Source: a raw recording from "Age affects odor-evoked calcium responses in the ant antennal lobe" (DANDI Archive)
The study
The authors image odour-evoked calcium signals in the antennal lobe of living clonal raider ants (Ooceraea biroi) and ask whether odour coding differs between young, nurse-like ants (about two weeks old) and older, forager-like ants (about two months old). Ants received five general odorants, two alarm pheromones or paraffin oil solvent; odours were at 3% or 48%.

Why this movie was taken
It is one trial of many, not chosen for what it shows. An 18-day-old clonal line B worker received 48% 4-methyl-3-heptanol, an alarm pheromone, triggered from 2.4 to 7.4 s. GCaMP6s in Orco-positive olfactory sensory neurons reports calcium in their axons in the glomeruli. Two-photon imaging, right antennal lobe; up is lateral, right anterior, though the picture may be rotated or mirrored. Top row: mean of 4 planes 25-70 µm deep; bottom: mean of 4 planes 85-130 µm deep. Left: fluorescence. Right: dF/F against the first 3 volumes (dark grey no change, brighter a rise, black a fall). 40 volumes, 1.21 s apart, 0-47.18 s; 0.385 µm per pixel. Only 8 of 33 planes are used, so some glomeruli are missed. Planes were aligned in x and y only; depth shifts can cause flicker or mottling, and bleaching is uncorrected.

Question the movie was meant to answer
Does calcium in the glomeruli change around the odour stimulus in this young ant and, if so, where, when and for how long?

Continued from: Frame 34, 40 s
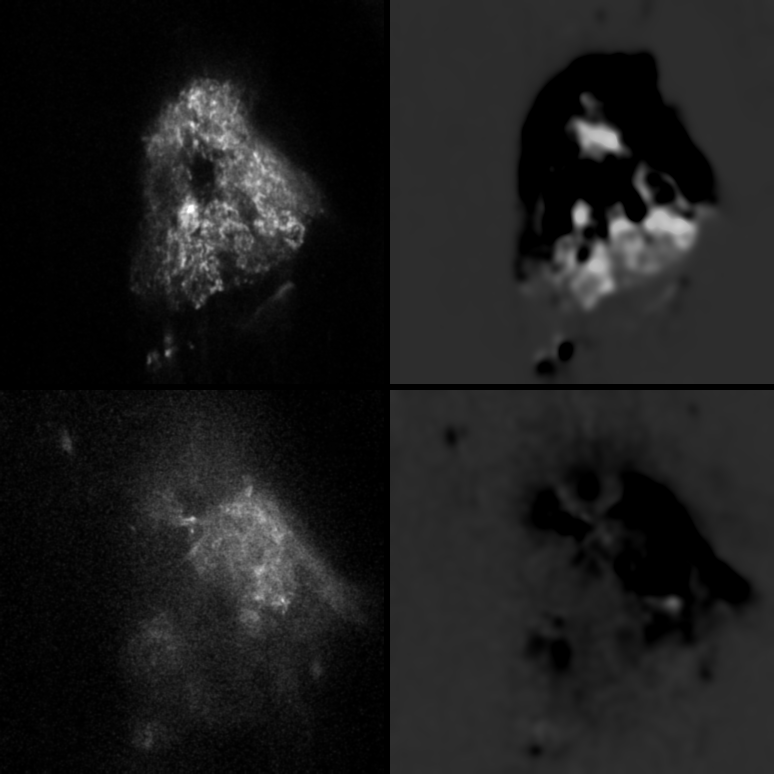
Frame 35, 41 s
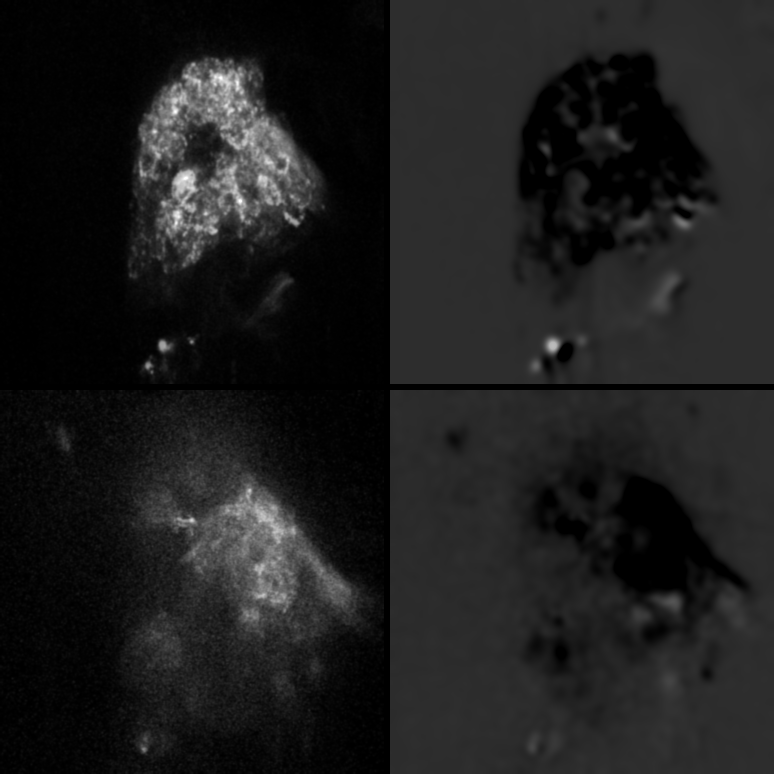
The brain springs back laterally within about one volume, and the broad medial rise at 40 s goes with it, so that rise came from axons pushed past the old margin rather than from pheromone input. The unlabelled gap reopens and moves laterally with the compact bright glomerulus, which is again a larger, filled unit close to its own baseline. The shallow mosaic stays mostly below baseline but is now mottled, with several rimmed glomeruli in view. The tissue is therefore probably still off in depth or slightly rotated, with some bleaching possible. A quick return after a strong shift resembles 30 s and 36 s, and fits a relaxing muscle or gut contraction.

In the deep planes, the antennal axon bundle brightens again, yet its lateral side remains dark in dF/F. Two small patches near the earlier responding units are faintly positive, much as at 38 s. Traces of calcium could remain there, but a slight misalignment would look the same, and nothing indicates renewed firing.

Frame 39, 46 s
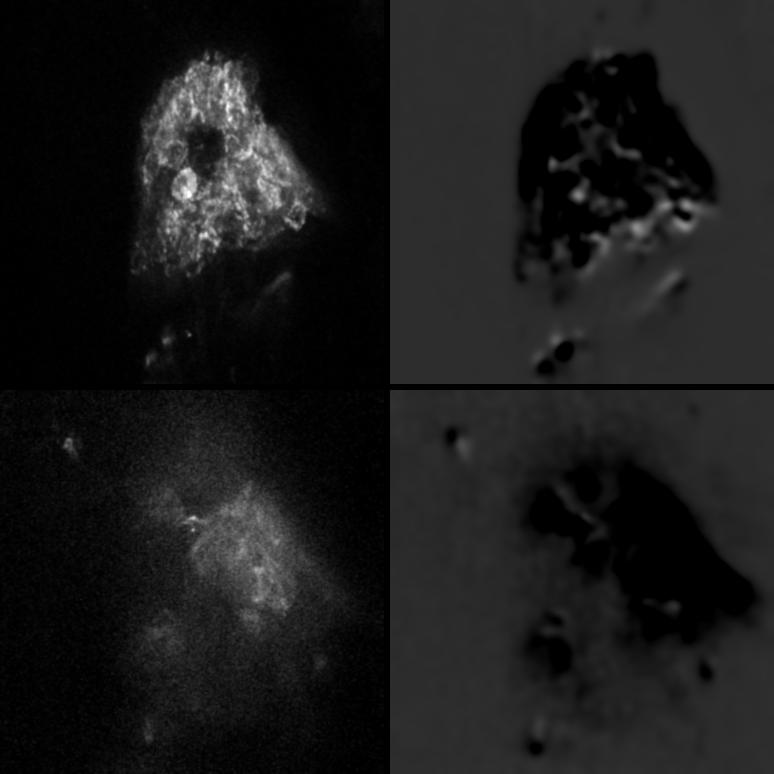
The lobe rests for four volumes and then moves again at 46 s, so the final darkening is displaced tissue, not an abrupt loss of sensory firing. The antennal axon bundle nearly vanishes from the deep planes within one volume, while shallow glomeruli gain sharper rims and the compact bright glomerulus becomes a rounded ring, as expected if the planes cut a different depth. The rise along the medial margin comes with this shift. It begins about 7 s after the 39 s lurch, which weakens my suggested 5 s rhythm; irregular muscle or gut contractions fit better.

The calm from 41 to 45 s is the better test of the odour response. With the bundle in view throughout, the main glomerulus never regains its strong signal, and the faint patches near it fluctuate and are weak by 45 s. That fits calcium having largely cleared. However, both depths stay below baseline even at rest, so a lasting depth offset or bleaching could still hide a small remainder.

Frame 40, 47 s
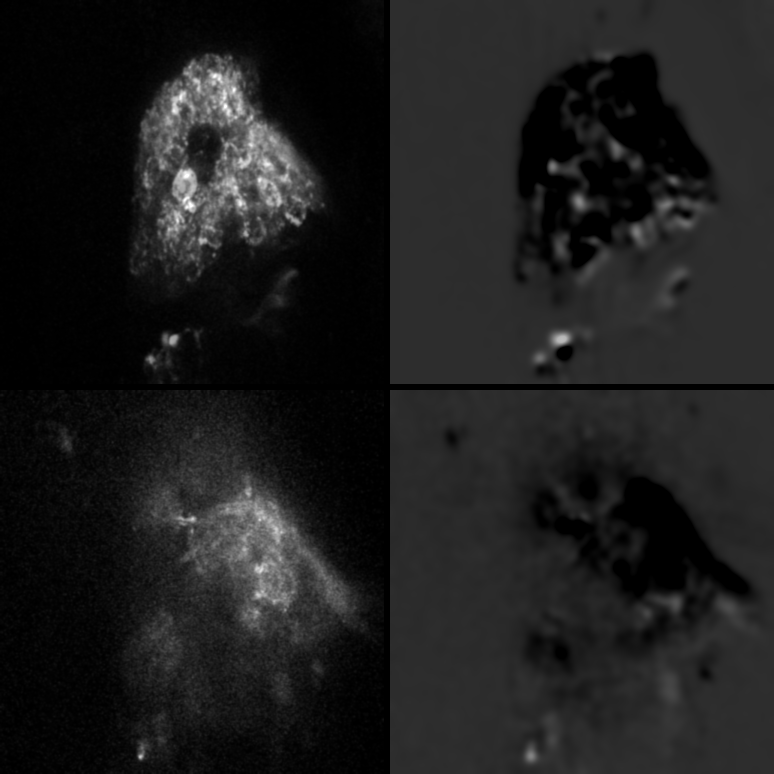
The brain starts to spring back as the recording ends, so the return of signal is tissue re-entering the planes, not renewed firing. The antennal axon bundle reappears beside the deep neuropil within one volume and much of the deep darkening lifts, but the bundle's lateral side stays well below baseline. In the shallow planes the unlabelled gap is larger and sharper, new rimmed glomeruli appear, and bright spots come into view outside the lobe, so the depth is still off.

A granular ring, probably a glomerulus, stands out just lateral to the responding pair, whose sites show only faint patchy dF/F, far weaker than the earlier response.

Overall, this trial supports sparse input: one deep glomerulus, perhaps with a smaller neighbour, rising about 5 s after the trigger to at least twice its resting brightness. It stayed high to about 22 s, was still about a third above rest at 33 s, and was close to its resting level from 36 s. Repeated movement and gradual dimming make that end approximate, and weak responses elsewhere cannot be excluded.

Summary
Orco-positive olfactory sensory neurons carry odour signals from the antenna to glomeruli, where spikes let calcium into their terminals; GCaMP6s reports this input, not what downstream neurons do with it. The lobe rested at 0 s, its terminals ringing several paler cores. No clear response accompanied the first seconds of the odour trigger (2.4-7.4 s). From 7-8 s a deep glomerulus at the medial edge of the neuropil, near the antennal axon bundle, brightened; it was compact by 10 s and at least doubled its resting brightness. It stayed high to about 22 s, fell to about 40% above rest by 24 s and was still about a third above at 33 s. A smaller neighbour brightened too, but less stably. This fits prolonged receptor firing in one or two glomeruli. Shallow changes were mostly mottling, rims and slow darkening, better explained by displacement and bleaching than by input. The brain shifted strongly at 29, 34-35, 39-40 and 46 s, by up to about 12 µm in the shallow planes, probably through muscle or gut contractions, and the large rises and falls then were moving tissue. Only faint deep signal remained by 47 s.

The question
Answered for one glomerulus. Calcium rose in one deep glomerulus from about 7-8 s; frames at 10 and 12 s show it best, because the surrounding neuropil then matches its pre-odour appearance while this glomerulus is about twice as bright. A changed depth is therefore an unlikely explanation. In another trial of the same ant with the same pheromone, a round unit in a similar place, medial to the bundle, was also raised from about 12 s to about 28 s, though that trial moves even more. The neighbour's response is probable rather than certain, since it flickers with the bundle. The main glomerulus was near its resting level from 36 s, but its surroundings had dimmed by about 30%, so a small remainder is possible. Weak responses elsewhere cannot be excluded, and no solvent trial was available for comparison.

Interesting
1. The deep rise starts about 5 s after the trigger and long outlasts it. Delayed delivery is a good explanation for the start: three recordings of other ants, two with this pheromone and one with isopropanol, also first rise at about 5-7 s. The long tail could reflect lingering pheromone or slow receptor shut-off; in one of those ants, calcium in several deep glomeruli took more than 20 s to fade. That ant also recruited many more deep glomeruli, so sparse input is not universal. Measuring odour at the antenna with a photoionisation detector and aligning volumes in three dimensions would test this.

2. The strongest brain movements here come more than 20 s after the odour. Delayed arousal by the alarm pheromone is possible, but in another trial of this ant the brain lurches before the odour trigger, so spontaneous gut or muscle contractions are at least sufficient. I am confident of the movement, not of its cause. Solvent trials with simultaneous video of the body and a calcium-independent fluorophore would separate these.

3. One compact shallow glomerulus beside the unlabelled gap is bright from the start, and some glomeruli have terminals around a paler core. The brightness could mean dense axons, strong expression or high resting activity; the cores could hold projection-neuron dendrites. The anatomy is fairly clear, the interpretation a guess. Co-labelling projection neurons, a calcium-independent marker and silencing antennal input would test both.

